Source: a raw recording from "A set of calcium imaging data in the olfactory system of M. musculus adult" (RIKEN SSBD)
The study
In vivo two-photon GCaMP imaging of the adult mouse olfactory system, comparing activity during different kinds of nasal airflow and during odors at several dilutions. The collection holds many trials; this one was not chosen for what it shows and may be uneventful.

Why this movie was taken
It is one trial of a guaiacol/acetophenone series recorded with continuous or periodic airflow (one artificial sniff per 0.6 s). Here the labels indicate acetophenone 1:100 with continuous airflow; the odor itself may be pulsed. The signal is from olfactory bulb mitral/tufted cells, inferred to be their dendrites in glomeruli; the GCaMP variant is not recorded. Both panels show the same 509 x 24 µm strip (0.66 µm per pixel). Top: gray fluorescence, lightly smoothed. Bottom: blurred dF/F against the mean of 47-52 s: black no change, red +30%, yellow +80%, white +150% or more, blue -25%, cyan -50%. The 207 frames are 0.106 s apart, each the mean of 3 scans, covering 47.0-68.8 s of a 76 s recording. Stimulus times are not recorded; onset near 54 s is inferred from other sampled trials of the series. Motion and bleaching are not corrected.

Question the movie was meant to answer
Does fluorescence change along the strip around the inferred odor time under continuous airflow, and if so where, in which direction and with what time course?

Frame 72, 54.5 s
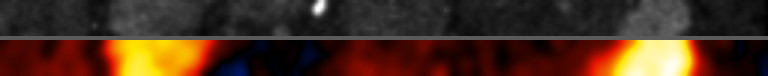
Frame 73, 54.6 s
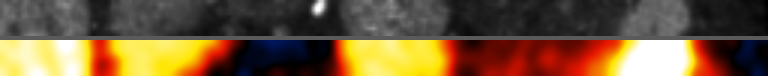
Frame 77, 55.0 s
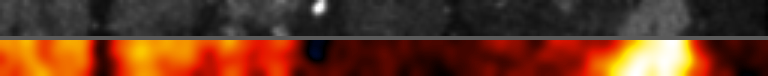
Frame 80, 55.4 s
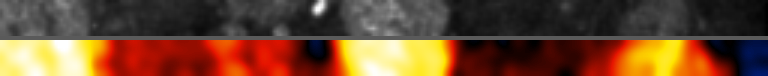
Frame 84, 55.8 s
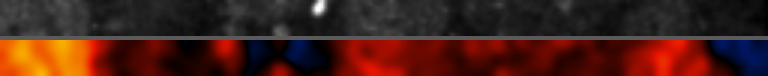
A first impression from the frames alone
Earliest responders fire once, ignore the later pulses and fall below baseline. Seen: both tufts rise one frame before any other. The far-end tuft passes +150% and stays high through the first gap, when the middle tuft has already fallen. Neither tuft answers the following bursts, and both sink to about -20 to -25% while near-end and middle tufts keep bursting. The far-end tuft also loses its flicker. Known: strong odor can silence receptor neurons through depolarization, and lateral inhibition can suppress output cells. Inference: the most sensitive receptor channels may be driven into silence. They would then mark odor onset, and the bulb would read continued strong odor from less sensitive glomeruli plus a loss of tonic activity in the best-tuned ones.

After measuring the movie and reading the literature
First-responding smell units fire once, then go silent
In one strip of a mouse's olfactory bulb, the two units that answered strong acetophenone first gave one large response and then almost stopped following the odor pulses and fell below their resting signal, although the same two units followed every pulse of another, more dilute odor.

What could not be tested comes first. No sensory terminals, no acetophenone dilution series, no guaiacol at matched strength, no GABA block and no odor-free trial were available. Cause is therefore inferred, and odor identity is confounded with dose.

What is seen: of five tufts that answer acetophenone, the two that reach half-peak first nearly stop answering, in two of two trials. The lead is about one frame, and two others cross threshold in that same frame. The far-end tuft peaks near +500%, bridges the first pulse gaps and falls through zero 1.6 s after its peak. From the third pulse on, its neighbour passes a lenient response cut on 0 of 7 and 0 of 8 pulses. The far-end tuft passes on 3 of 7 and 0 of 8, with a remnant of 5-8% of its guaiacol pulse size. The other four tufts pass on every pulse. Both sink to about half of baseline or less; the neighbour recovers by 66 s in this trial, the far-end tuft does not. Registration is stable and no clipping hides pulses.

The guaiacol trials show that this is reversible and depends on the stimulus: the same two tufts respond on 9/9, 10/10 and 10/10 pulses, the far-end one at similar height in continuous flow. In the one periodic acetophenone trial, airflow-driven rhythm in these tufts falls to 3% and 8% of its earlier size. After guaiacol it also falls, but to about 40%, so some loss follows any strong response.

Collapse of over-driven sensory input, by adaptation or depolarization-induced silencing, fits best, at about 50%. Inhibition within the glomerulus or on its terminals is a serious rival. Inhibition from neighbours fits less well: an unresponsive tuft dips by only 25-37% and recovers while the far-end tuft stays near -66%, although slow inhibition cannot be excluded. Several measurements cut against the favored account. The near-end tuft reaches a similar peak without failing, and the idea that lingering odor prolongs silence is suggested by the periodic trial but not by this one, where the near-end and middle tufts are at or below baseline just after the odor. High sensitivity of the early tufts, and their marking of odor onset, were not tested.

The phenomenon is largely known. Glutamate imaging already shows pulse-locked drive becoming highly adapting as concentration rises, and lowered glutamate with suppressed output (PMC8059884). Other opened papers favor silenced receptor neurons (PMC7198493) or bulbar inhibition (PMC11908152). What is left is a clean example in one strip, with a second-odor comparison and a near-total loss of airflow following. The likely source paper and Lecoq 2009 could not be read, so priority is unknown.

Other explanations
1. Inhibition inside the same glomerulus, or presynaptic inhibition of its terminals (about 27%). For: local to two tufts; F undershoots after guaiacol too. Against: F peaks near +500% with guaiacol yet follows 9/9 and 10/10 pulses in continuous flow. Its own size is thus not a sufficient trigger, but a larger sensory drive, hidden by indicator saturation, could be.

2. Lateral inhibition from acetophenone-activated glomeruli (about 15%). For: A, C and D burst with acetophenone and not with guaiacol; the unresponsive tuft G dips by 25-37% and A dips about 5% with guaiacol. Against: G returns to about 0 by 67 s while F stays near -66%; F's suppression outlasts neighbours' bursts; A, C, D, E are not silenced. Slow inhibition is not excluded.

3. Block within the mitral/tufted cells (about 6%). Against, by inference: a blocked depolarized dendrite might be expected to hold calcium up, not below rest.

4. Artefact (<2%): motion, bleaching, colour scale, clipping. Against: stable registration, followers alongside, repeat in #36, absence with guaiacol, no clipping.

Could projection, averaging or excerpting have made it? The data are a single-plane strip, not a projection. Three-scan averaging limits the onset order to about one frame but cannot erase 1.66 Hz pulses, since neighbours show them. Unsubtracted or altered black level changes percentages, not the raw-unit pulse ratio (0.02-0.08). Blur and out-of-focus light could explain B's remnant and part of F's. The excerpt ends at 68.8 s, so F's recovery within the trial is unseen.

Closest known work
Nearest opened: PMC8059884 (passages read). Glutamate imaging on mitral/tufted dendrites: in many glomerulus-odor pairs, inhalation-locked transients at low concentration became highly adapting at higher concentration; suppressive calcium responses were nearly always accompanied by lowered glutamate, with sensory adaptation (citing Lecoq 2009), receptor-level inhibition or loss of ongoing drive proposed. Same: strong-odor failure to follow, fall below baseline. Left as new: failure in the 2 first-responding of 5 responding tufts of one strip, the second-odor comparison, and airflow following reduced to 3-8% for seconds in one periodic trial.

PMC7198493 (opened): receptor neurons lacking OMP are silenced by sustained depolarization under cAMP load or airflow stimuli. Proposed mechanism the same; genotype and site differ.

PMC11908152 (opened; preprint): non-monotonic mitral/tufted glomeruli, linked to sensitivity and attributed to inhibition; it says the drop is not rapid adaptation. Acetophenone among its odors. Supports rivals 1-2.

PMC12236928 (opened; preprint): earliest glomeruli carry identity and later ones are suppressed; here the earliest fail, over seconds.

PMC8474650 (opened; opening passages only): bulb output adapts to repeated odor while input stays relatively stable; supports a bulbar rival.

PMC5890244 (opened): strongest ligand gives an early stereotyped burst, then diversity.

Lecoq 2009, "Peripheral adaptation codes for high odor concentration in glomeruli" (PMC6666444): could not be opened; by title a near precedent.

PMC5517565, PMC6597857 (opened): background.

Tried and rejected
Drift, focus, bleaching, repeated frames, clipping: rejected. Loss of flicker as independent evidence: rejected. Complete absence of later responses in F: rejected; 5-8% remains, in both row halves and both trials. "One burst" for F: revised to a merged plateau. A clear one-frame lead over all others: narrowed; A and D cross threshold in the same frame. Lasting to the last frame in both tufts: only F in #34. Undershoot as specific to silent tufts: rejected, C and D show it after odor in #34. Loss of airflow rhythm as unique to acetophenone: narrowed, guaiacol causes a partial loss. Claim that B's remnant shares A's phase: weakened, it holds for the ROI mean but column phases scatter. "Odor-specific": narrowed to stimulus-specific, because dilution also differs.

